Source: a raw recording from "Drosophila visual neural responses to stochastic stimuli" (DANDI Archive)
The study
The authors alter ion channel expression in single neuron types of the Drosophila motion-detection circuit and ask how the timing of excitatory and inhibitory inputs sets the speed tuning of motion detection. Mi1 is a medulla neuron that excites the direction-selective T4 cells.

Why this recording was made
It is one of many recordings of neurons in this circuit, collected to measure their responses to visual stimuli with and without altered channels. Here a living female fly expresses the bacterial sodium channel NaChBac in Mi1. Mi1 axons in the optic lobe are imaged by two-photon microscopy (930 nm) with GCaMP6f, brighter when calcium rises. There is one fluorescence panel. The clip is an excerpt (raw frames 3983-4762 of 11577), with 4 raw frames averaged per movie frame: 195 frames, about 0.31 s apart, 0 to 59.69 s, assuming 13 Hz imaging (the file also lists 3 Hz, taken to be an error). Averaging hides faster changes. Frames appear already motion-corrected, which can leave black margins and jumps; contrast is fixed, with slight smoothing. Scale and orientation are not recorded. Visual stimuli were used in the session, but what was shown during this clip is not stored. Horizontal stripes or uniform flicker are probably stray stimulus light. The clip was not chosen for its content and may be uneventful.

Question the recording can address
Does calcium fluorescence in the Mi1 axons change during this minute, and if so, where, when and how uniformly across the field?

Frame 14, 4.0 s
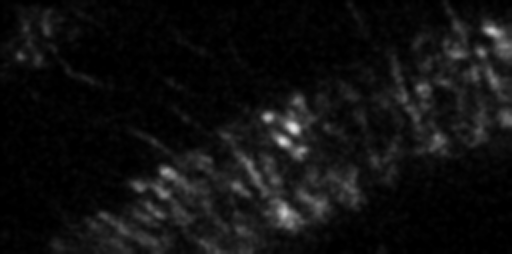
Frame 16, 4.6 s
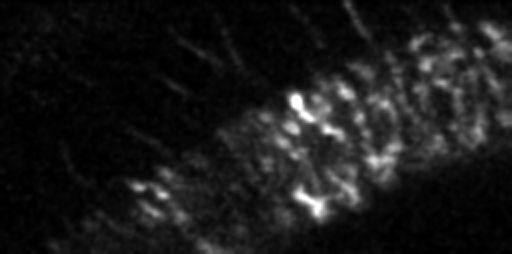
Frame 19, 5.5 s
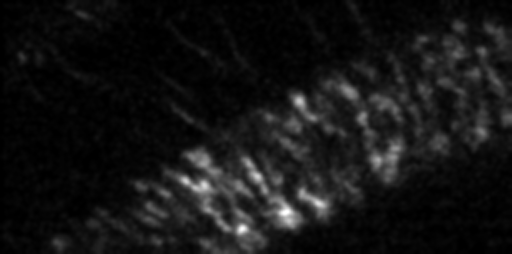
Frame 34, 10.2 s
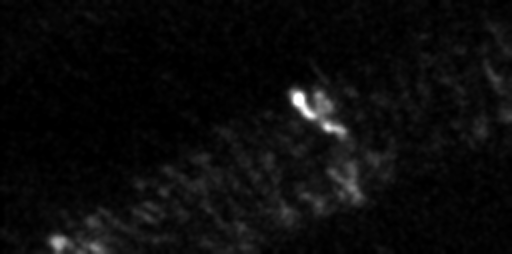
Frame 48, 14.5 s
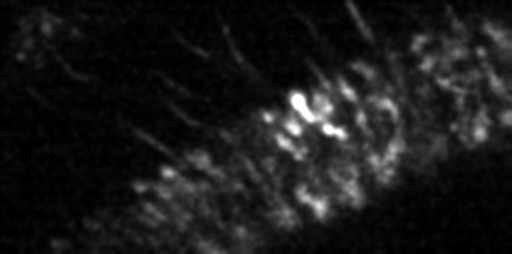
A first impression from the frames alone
The broad activations recur about every 10 s, which the notes and summary missed. Seen in the frames: broad activity with kinked-process involvement appears at 4.6, 14.5, 24.3, 34.5, 44.3-44.6 and 54.5-55.1 s. Counting from frames 16, 48, 80, 113, 145 and 178, the steps are 32, 32, 33, 32 and 33 frames, or about 10 s at the assumed 13 Hz. The summary lists all but the 24.3 s event, which fills its 20 s gap. It reports no steady rhythm, but that was judged on single processes that fire about 30 times a minute, where a slow cycle is easily buried. Inference: the likeliest cause is a stimulus or stimulus segment repeated about every 10 s. That would make much of this activity stimulus-locked and weaken the readings of arousal and free-running NaChBac rhythm. A slow internal or behavioural cycle remains possible. The displayed frames were partly chosen near large changes, so selection could flatter the regularity.

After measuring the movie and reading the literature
Ten-second nerve bursts follow the hidden flicker's end
In one minute of recording from one fly, most of the imaged visual nerve endings brightened together in 6 of 6 ten-second cycles, each time within about a second after a roughly 5-second bout of flickering stimulus light, read from stray light in the dark part of the picture, had stopped.

What could not be tested comes first: no stimulus log, full recording, second clip of this fly or unmanipulated control was available, and the source paper could not be opened. The offset burst described below failed to repeat in 4 of 4 other flies.

The first reader saw broad activations of Mi1 axons about every 10 s and guessed a repeated stimulus. The observation holds: a broad rise occurs in 6 of 6 cycles, and all 5 band-mean peaks above 56 are among them. It is not a clean oscillation. The 24.3 s event is no taller than an off-phase peak, 5 of 14 peaks above 50 occur during flicker, and a three-harmonic waveform explains 41% of variance. Local firing continues throughout. Surrogates did not match the rhythm, and image shifts do not follow it.

The dark background supplies a clock. In 5 of 5 clips it fluctuates for about 5 s and is quiet for about 5 s. Its period, fitted without the band signal, is 129.5-132 raw frames. Phases from five subjects align on one schedule, p=0.0007 after allowing for tuning of the period. Two of these flies carry slowpoke rather than NaChBac. A scheduled stimulus segment is therefore the best explanation; that it alternates stochastic flicker with a steady field is inferred.

In the other four flies the band is brighter in flicker than late in the steady period. In this fly the two levels are equal (35.4 and 34.7), and the burst follows flicker's end: 36.6 before, 54.0 after, in 6 of 6 cycles and 96% of band pixels. Peaks lag the estimated stop by 0.16-0.86 s; 2.2% of circular shifts give as large a step. The others exceed late flicker in 0 of 6, 0 of 6, 0 of 5 and 1 of 5 cycles. Thus the burst is a property seen in one fly, not in the genotype: 1 of 3 NaChBac flies. Response to the steady field, adaptation, disinhibition and channel rebound are all untested.

Could processing make it? Four-frame averaging blurs timing to about 0.3 s but cannot create a 10 s cycle. The 195-frame excerpt limits the count to six cycles. Fixed contrast cannot create it. Tissue light does leak into the background (zero-lag correlation 0.38-0.60), but the mean background does not step at offset (0.09 +/- 0.15).

The nearest opened paper, PMC13211874, images Mi1 terminals with 10 s flash epochs and continuous noise. Only the offset timing in one fly is left as new. The 10 s recurrence itself is ordinary experimental design.

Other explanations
1) Free-running NaChBac rhythm. For: NaChBac lengthens depolarisation (PMC12487611). Against: same period in 2 of 2 Slo flies, background envelope, common schedule. About 2%. Irregular local firing may still be intrinsic.
2) Arousal or behavioural cycle. Against: same schedule across flies; motion correlation 0.05. About 1%; not directly measured.
3) Stray light itself adds the burst. Against: background step at offset 0.09 +/- 0.15, band step 17.1. Under 2%.
4) Chance or selection. Against: surrogates and five-fly phase test. Under 1%.
5) Background flicker is tissue fluorescence, mis-phasing the clock. For: zero-lag background-band correlation 0.38-0.60, so some leak exists. Against: in this fly band level is equal in flicker and late steady periods (35.4 vs 34.7) while background flicker differs, and its quiet half contains the bursts. About 3%.
6) Cause of offset timing (inference): ON or post-adaptation response to the steady field about 60%; network disinhibition about 25%; channel rebound about 15%. Two other NaChBac flies lack it, which counts against a general channel effect.

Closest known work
Nearest opened: PMC13211874 (passages). Same: GCaMP6f in Mi1 axon terminals, 10 s stimulus epochs (5 s ON, 5 s OFF flashes), steady gray as baseline. Differs: continuous 500 s ternary noise rather than noise alternating every 5 s; no NaChBac; no burst after noise in passages read. Left as new: only the offset-timed population burst, in one fly.
PMC12487611 (opened, passages): NaChBac in Kenyon cells, reviewing plateaus and reporting reduced odour-evoked calcium; different cell and stimulus, no offset burst in passages read.
PMC6584069 (abstract only): mouse auditory post-inhibitory offset bursts; analogy only.

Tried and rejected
Phase from band signal alone: this fly was 0.23 cycle off the others, explained once the flicker phase was read. Frozen noise repeated each cycle: high-pass pattern correlation rises at the cycle lag (0.09-0.25), but cycle edges could do this; no claim. Stray-light-to-band cross-correlation as a response kernel: confounded by scattered fluorescence at zero lag. Corner background: carries the band's slow signal in at least three other flies; darkest 6% used instead. Autocorrelation of the flicker envelope is weak (0.17 at lag 35 here, 0.22-0.30 at 32-34 elsewhere), so its period rests on the square-wave fit. In 15982862 the AR(1) test is strong, while in 15982706 it is weaker (p=0.014).

